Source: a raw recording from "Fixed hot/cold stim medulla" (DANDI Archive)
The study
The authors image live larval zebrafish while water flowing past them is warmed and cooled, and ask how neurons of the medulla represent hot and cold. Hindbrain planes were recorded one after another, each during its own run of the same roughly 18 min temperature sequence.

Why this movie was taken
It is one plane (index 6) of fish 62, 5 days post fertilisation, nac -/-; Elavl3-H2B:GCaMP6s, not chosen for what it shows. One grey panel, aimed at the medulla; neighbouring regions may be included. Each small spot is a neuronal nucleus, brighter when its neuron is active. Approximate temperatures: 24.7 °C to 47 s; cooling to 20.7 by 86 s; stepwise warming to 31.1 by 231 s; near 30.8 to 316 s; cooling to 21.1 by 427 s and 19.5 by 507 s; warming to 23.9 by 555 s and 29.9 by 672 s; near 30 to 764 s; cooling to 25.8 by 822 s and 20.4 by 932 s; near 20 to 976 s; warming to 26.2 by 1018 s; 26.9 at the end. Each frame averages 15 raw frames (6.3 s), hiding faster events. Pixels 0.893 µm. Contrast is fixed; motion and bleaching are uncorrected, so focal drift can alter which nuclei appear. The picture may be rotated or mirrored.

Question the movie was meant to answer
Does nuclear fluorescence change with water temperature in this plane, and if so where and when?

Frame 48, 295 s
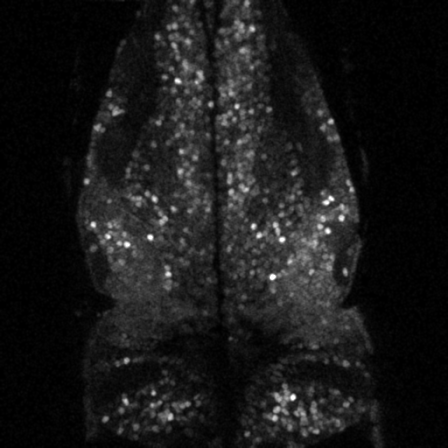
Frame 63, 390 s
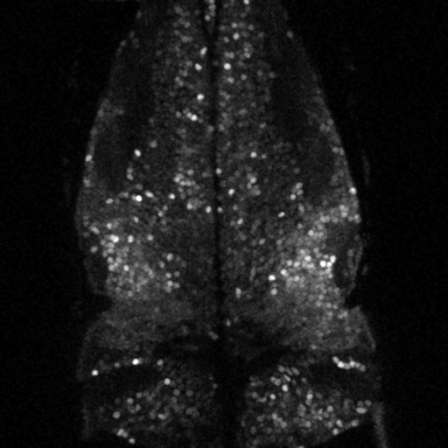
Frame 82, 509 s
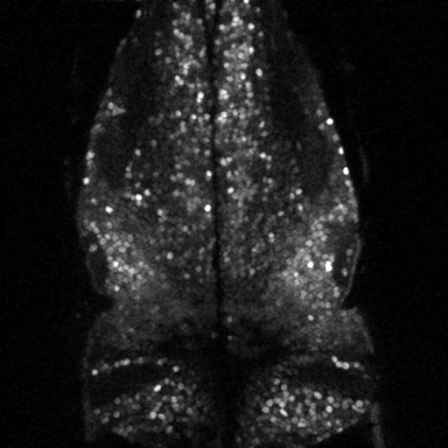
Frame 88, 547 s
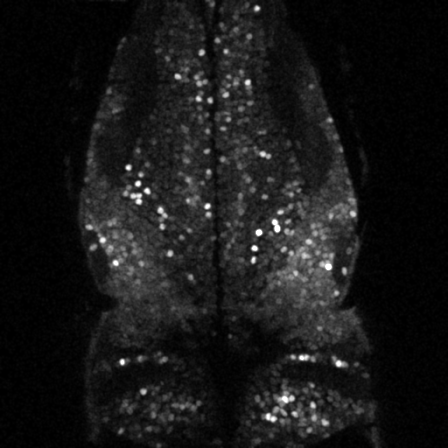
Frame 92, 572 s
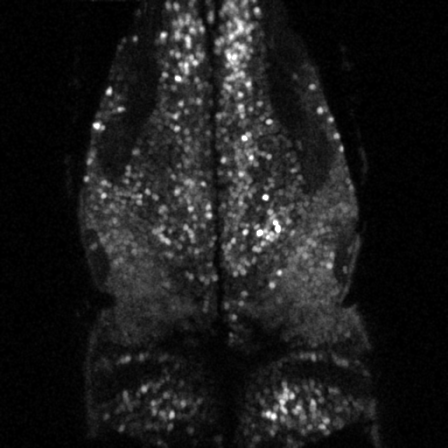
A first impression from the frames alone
Bilateral isolated nuclei lit in both hot holds, whether chains or columns are showing: possible delayed warm-active neurons. Seen: the same isolated nuclei are bright at 270, 295, 302, 333 and 364 s, and again at 697, 729, 760, 766 and 792 s. The best-followed nucleus, beside the inner end of the chain opposite the more continuous column, is not evident at 239 s, 390 s, 666 s or 823 s. It stays lit at 729 s, when chains are strong and columns quiet, and at 760-766 s, when the reverse holds, so the depth swap proposed for those two groups does not explain it simply. The notes treat these cells only in passing and conclude that no group tracked warmth reliably. Inference: a small warm-active group may switch on tens of seconds after heat arrives and off only when cooling reaches about 26 °C. The main alternative is a lagging, heat-linked change of imaging depth that brings constitutively bright nuclei into view.

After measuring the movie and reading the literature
Paired hindbrain nuclei brighten with warm water
In one zebrafish larva, four nuclei in the hindbrain, two on each side, brightened strongly in both of two warm periods and faded after cooling; they are probably warm-activated nerve cells, but a heat-linked shift of the microscope's focus is not ruled out.

Four hindbrain nuclei, two on each side in near mirror positions, brighten strongly in both warm periods of this recording (4 of 4 followed cells, 2 of 2 periods). They were chosen because they did so. Between 20 and 27 °C during baseline and rewarming they sit at the level of their surroundings, and the rings around them hardly change. The first reader's observation is right, with softer edges than described: some cells are lit at 238 and 390 s, and several plateaus are clipped by the display.

Whether this is neural activity is not settled. The deciding tests, a marker that does not depend on activity or the same cells in neighbouring planes, could not be run. The test that could be run used the fine pattern of neighbouring nuclei as a sign of depth. It came out mixed. Against activity: with jerky frames removed, no silent period matches the hot pattern as well as the typical bright period at the wider radius, L2 never dissociates from its surroundings (0 of 22 bins), and the test cannot see the direction of a drift. Across the plane about as many nuclei vanish in the heat as appear, and image structure itself follows temperature, so some focal change is likely. For activity: in L1, R1 and R2 some silent periods match better than the poorest bright ones (14 of 23, 6 of 24 and 5 of 23 bins), and the best silent match is within 0.03-0.07 of the bright median although the cell has lost over 85% of its signal. I put warm-activated neurons at about 60%.

The puzzling timing, on late and off only near 26 °C, is described by a threshold of about 28-29 °C (29.7 in R1) followed by a lag of about a minute in three cells and 17 s in R1. No separate memory is needed. The cause of the lag is untested: slow warming of the fish, slow nuclear calcium, slow inputs, or slow movement of the tissue would all serve, and clipping affects the fit.

Could processing have made it? Averaging to 6.3 s cannot create changes lasting 100 s or more; fixed contrast and clipping flatten the tops only; sideways motion was corrected. Uncorrected depth drift could have made it, wholly or in part.

Similar time courses exceed chance in 2 of 5 other movies, both planes of the same fish (6 of 224 and 11 of 439 nuclei); the second-fish hits (2 of 478) do not exceed their null. In plane 0 none of 8 cells could be separated from focus.

The source paper was not found (ten searches). The nearest paper opened, PMC13121368, does not test water temperature in the passages read. Warm-responsive hindbrain cells are an expected class here, so only the paired location and time course would be new.

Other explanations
1. Heat-linked, lagging focus shift that brings constitutively bright nuclei into the plane: about 30% overall, about 45% for L2, whose small neighbours appear with it. Evidence for and against as above. R1's early fade coincides in part with a changing neighbour pattern (match 0.83 to 0.66 at 763-788 s), so its shorter lag is not clean evidence of a different response. In plane 0, 0 of 8 cells dissociate from focus, although 12 nuclei were gained and 0 lost there.
2. Mixture: real warm responses whose offsets are distorted by focus, especially in the first cooling (match 0.26-0.69 at 361-436 s). Likely to some degree under either reading.
3. Heat-provoked movement or arousal: about 10%, no behaviour record; jerk frames exist but 5 of the 12 fall at 113-175 or 1005-1011 s, with the cells off.
4. Direct thermal change in GCaMP brightness: unlikely, neighbours stay flat.
5. Hysteresis or persistent activity: not required.
6. Saturation: flattens the tops, does not create the on/off change.

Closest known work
Nearest opened: PMC13121368 (passages only), whole-brain activity mapping in larval zebrafish; the passages read concern acoustic stimuli, and it mentions, citing Palieri 2024, a preoptic role in temperature navigation. Same animal; differs in stimulus, region and method. PMC13541626 (passages only): whole-brain voltage imaging, temperature appears only as an experimental condition. Not opened: PMC10849091 Palieri 2024 (not in collection); PMC5503995 (abstract only), rat parabrachial thermosensory pathway. From memory, unread: Haesemeyer 2018 (Neuron), heat-responsive hindbrain cells in larval zebrafish; two guessed ids failed. Left as new, if real: only the mirror-paired location and time course of these four nuclei.

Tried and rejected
Coarse texture match: many matched OFF frames, but too coarse; replaced by a fine fingerprint, then repeated without jerk frames and with equal bin sizes, which weakened the first result. Edge components as depth regressors: confounded with temperature. Sideways shift: correlation with temperature -0.01 and -0.28 in this movie, not an explanation. Hysteresis model: unnecessary. Claim from the first draft that R1's shorter lag shows a distinct cell response: withdrawn, as focus changes at the same time. Gained/lost count: went against the neuronal reading in this plane.

